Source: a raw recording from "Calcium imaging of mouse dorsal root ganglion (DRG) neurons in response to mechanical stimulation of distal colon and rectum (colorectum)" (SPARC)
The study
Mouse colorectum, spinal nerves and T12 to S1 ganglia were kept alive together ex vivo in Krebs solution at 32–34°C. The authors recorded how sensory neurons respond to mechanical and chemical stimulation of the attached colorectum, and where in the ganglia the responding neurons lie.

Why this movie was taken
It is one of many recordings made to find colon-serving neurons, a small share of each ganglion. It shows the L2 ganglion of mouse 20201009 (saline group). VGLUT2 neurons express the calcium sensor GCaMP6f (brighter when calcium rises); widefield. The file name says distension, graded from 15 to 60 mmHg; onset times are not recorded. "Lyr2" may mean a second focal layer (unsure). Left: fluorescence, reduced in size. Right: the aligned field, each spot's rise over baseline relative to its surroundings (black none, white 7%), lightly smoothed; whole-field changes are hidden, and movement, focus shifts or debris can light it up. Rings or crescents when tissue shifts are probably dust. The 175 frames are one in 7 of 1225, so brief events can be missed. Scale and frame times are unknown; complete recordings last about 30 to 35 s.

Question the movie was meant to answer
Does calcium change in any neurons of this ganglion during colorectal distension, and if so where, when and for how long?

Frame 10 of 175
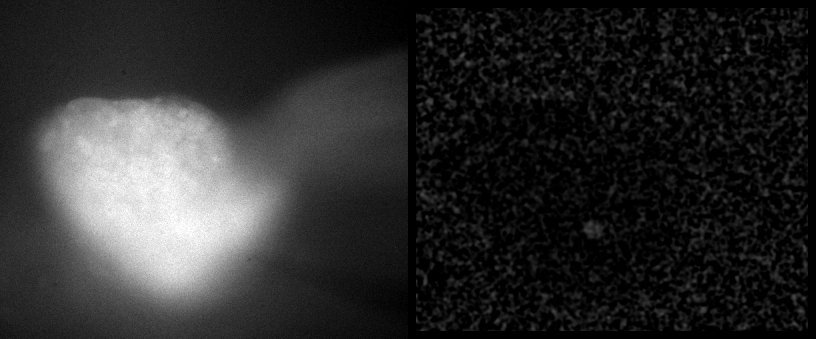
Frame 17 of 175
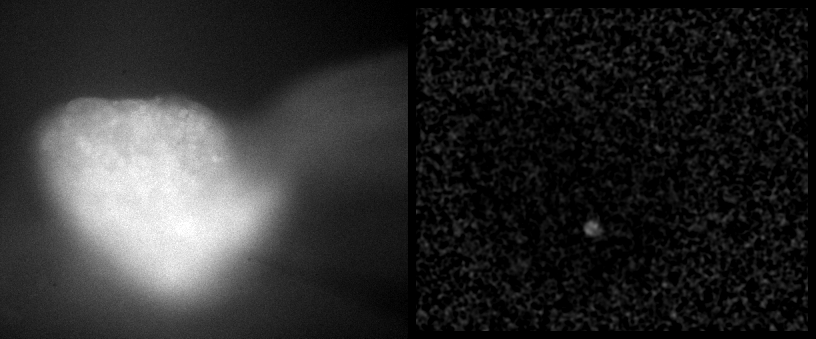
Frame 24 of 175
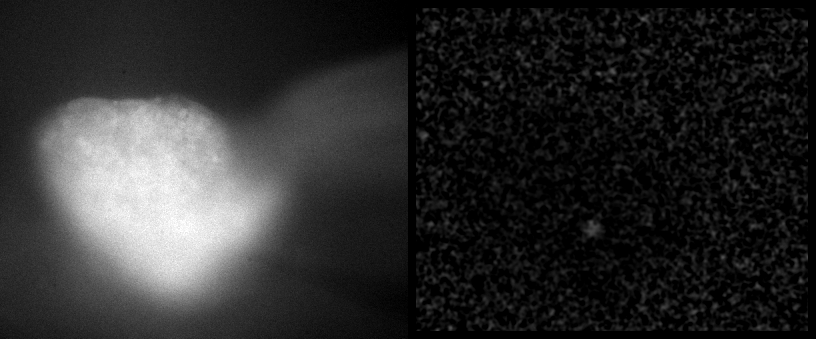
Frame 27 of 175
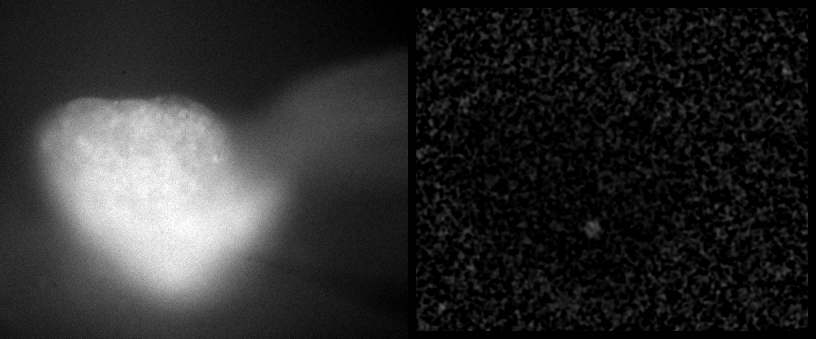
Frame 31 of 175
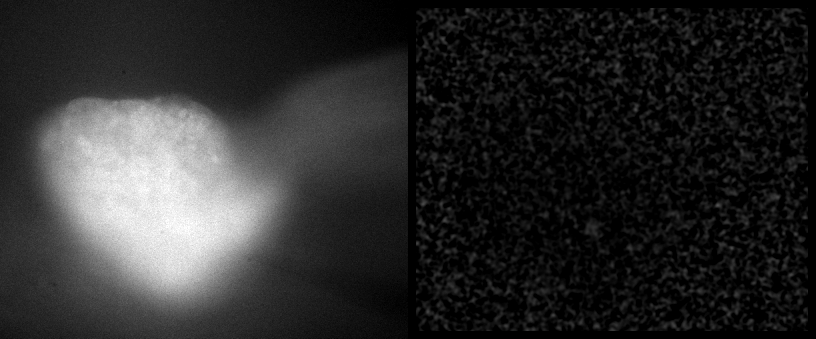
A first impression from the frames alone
One neuron gives two strong calcium episodes of similar peak size, each falling to a reduced shoulder before recovery, but with different onsets. Seen: a soma-sized patch at one fixed place rises from about frame 8, dips slightly, peaks near 17-18, stays near peak to 21 and holds a reduced level at 23-29. The same patch rises at 151-155, falls straight from its peak and holds a lower shoulder to about 167. Both peaks are about 2-3% at most. Known: GCaMP6f in DRG somata usually recovers in 1-2 s, so each episode outlasts a single transient if the recording has the usual length. Inference: the shared peak-plus-shoulder suggests firing that starts fast and then slows, or mitochondrial calcium release. The stepped first onset and abrupt second onset suggest that the drive differed. A colon afferent with a fast phase and a slow phase would fit, and so would irregular bursting.

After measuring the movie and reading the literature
One ganglion cell shows long, irregular calcium rises
One nerve cell in a mouse sensory ganglion shows two long calcium rises of similar size, one starting in two stages and one rising more directly, but their timing does not reliably follow the gut stretch and only the later one appears again in a repeat recording.

The decisive tests for cause, spikes and a valve log, are not available, so the cause of these signals is untested.

What is seen: one round, fixed spot in the ganglion brightens twice by about 3%. The first episode climbs in two stages from frame 8, peaks at 18 and stays at a reduced level at 23-29. The second rises over about five frames from 150, peaks at 155 and falls to a lower level until about 166. In the fluorescence panel both rise 2.75%, which none of 150 control patches reaches. The first peak is partly clipped; corrected values are 3.4 and 3.1%. Two small events and a third, unfinished rise were missed.

The shoulder is less certain. The right panel is smoothed in time and baseline-subtracted, and one frame in seven was kept, so its crests could be softened or brief spikes lost. In the unsmoothed left panel the misfit to a single exponential is modest, and two exponentials improve episode 2 only at p = 0.043. The slow decay is firmer: 12-15 frames, against 4.6 for a smaller, brief event of the same cell. Renewed firing is the likeliest cause, since these signals summate above 0.5 Hz, but slow clearance of a large calcium load remains a real rival.

Timing: both movies of this ganglion show the same four-part staircase of tissue shifts, very probably the four published 5-second pressure steps. Read that way, the first episode fills the gentlest step, the cell is nearly silent in the stronger three, and the second begins about four seconds after the last release. Lyr1 is a separate trial; there the early episode is absent, firing starts at frame 121 and another rise begins near 150.

Tests run against a timing claim all failed to support it. Activity is not locked to the steps (p = 0.47 and 0.96), silence at the strongest step is not significant (p = 0.17 and 0.62), and 14% of random shifts reproduce the shared late onset. A contraction after release is possible: the methods passage read lists no nifedipine, and muscular afferents respond to contraction. No tissue shift marks the onset. Whether this cell serves the colon is unproven.

The nearest paper opened is PMC7991386, the source study. Its text reports evoked transients and pressure classes, not this pattern; its trace figures could not be viewed. What is left is one irregular cell in two trials, an ordinary case worth a full-rate check. Nothing is claimed for other cells or ganglia.

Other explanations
1. Slow or two-phase calcium clearance, including mitochondrial or store release, after one burst. For: two exponentials suffice for episode 2; the single-exponential misfit is modest; large loads may clear more slowly than the small frame-88 event. Against: two-stage onset, small secondary rise near 166, later re-rise. About 0.25.

2. Delayed response to release of distension, for example a gut contraction (a possible cause, can coexist with the best explanation). For: late rise near frame 150 in 2 of 2 trials; no nifedipine in the methods passage read, present in the 2019 study; muscular afferents respond to contraction. Against: 14% of circular shifts give the same coincidence; no tissue shift at onset; the cell already fires at 121-146 in Lyr1. About 0.12.

3. Pressure-coding colon afferent. For: main episode 1 fills the inferred first step. Against: near silence at the higher steps, absent in Lyr1 step 1, no step locking. About 0.07.

4. Focus, movement or bleaching artefact. Against: fixed spot, flat ring, 1-px shifts at frames 105-106 and 130 give no signal. Under 0.03. Clipping is real but only flattens peak 1.

5. Two overlapping cells at different depths. Centroids agree within 0.5 px in the movie, about 1 px across movies; not fully excluded in widefield. About 0.05.

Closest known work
Nearest: PMC7991386 (opened). Same preparation and stimulus; single-spike transients last 1.31 s and baseline summates above 0.5 Hz. What is left as new is only one cell's irregular trace in two trials, which fits none of the paper's classes on inferred step times.

PMC6513768 (opened): L5-S1 study; GCaMP6f returns to baseline in 1-2 s, and summed signal is a proxy of rate. Differs: nifedipine and indomethacin present, L2 not studied, no post-release activity found in the passages read.

PMC6288476 (opened, passages): review; muscular afferents respond to contraction, and mesenteric splanchnic afferents often adapt rapidly. Differs: no such soma trace seen in the passages.

PMC3791392 (opened, passages): stretch-evoked calcium in colon afferent endings with nifedipine and hexamethonium. Differs: endings, maintained stretch.

PMC6971316 and PMC12401814: abstract openings only, not opened.

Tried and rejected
Step locking: no cell trace of six tested is more active in the steps than outside them (p = 0.23 to 0.96). Silence at 60 mmHg as a real property: p = 0.17 and 0.62, rejected as a claim. Shared late onset: 14% by chance. Whole-trace similarity between trials: 23% of shifts equal or higher. Two-crest count in other movies: rule failed its positive control, dropped. Simultaneous two-plane recording: rejected. Movement artefact: rejected. Clipping as cause of equal peaks: corrected, similarity roughly survives. First analysis of four movies split the panels wrongly, redone; the staircase is small in the L6 movie and ambiguous in T12 and T13, so timing was not pooled.

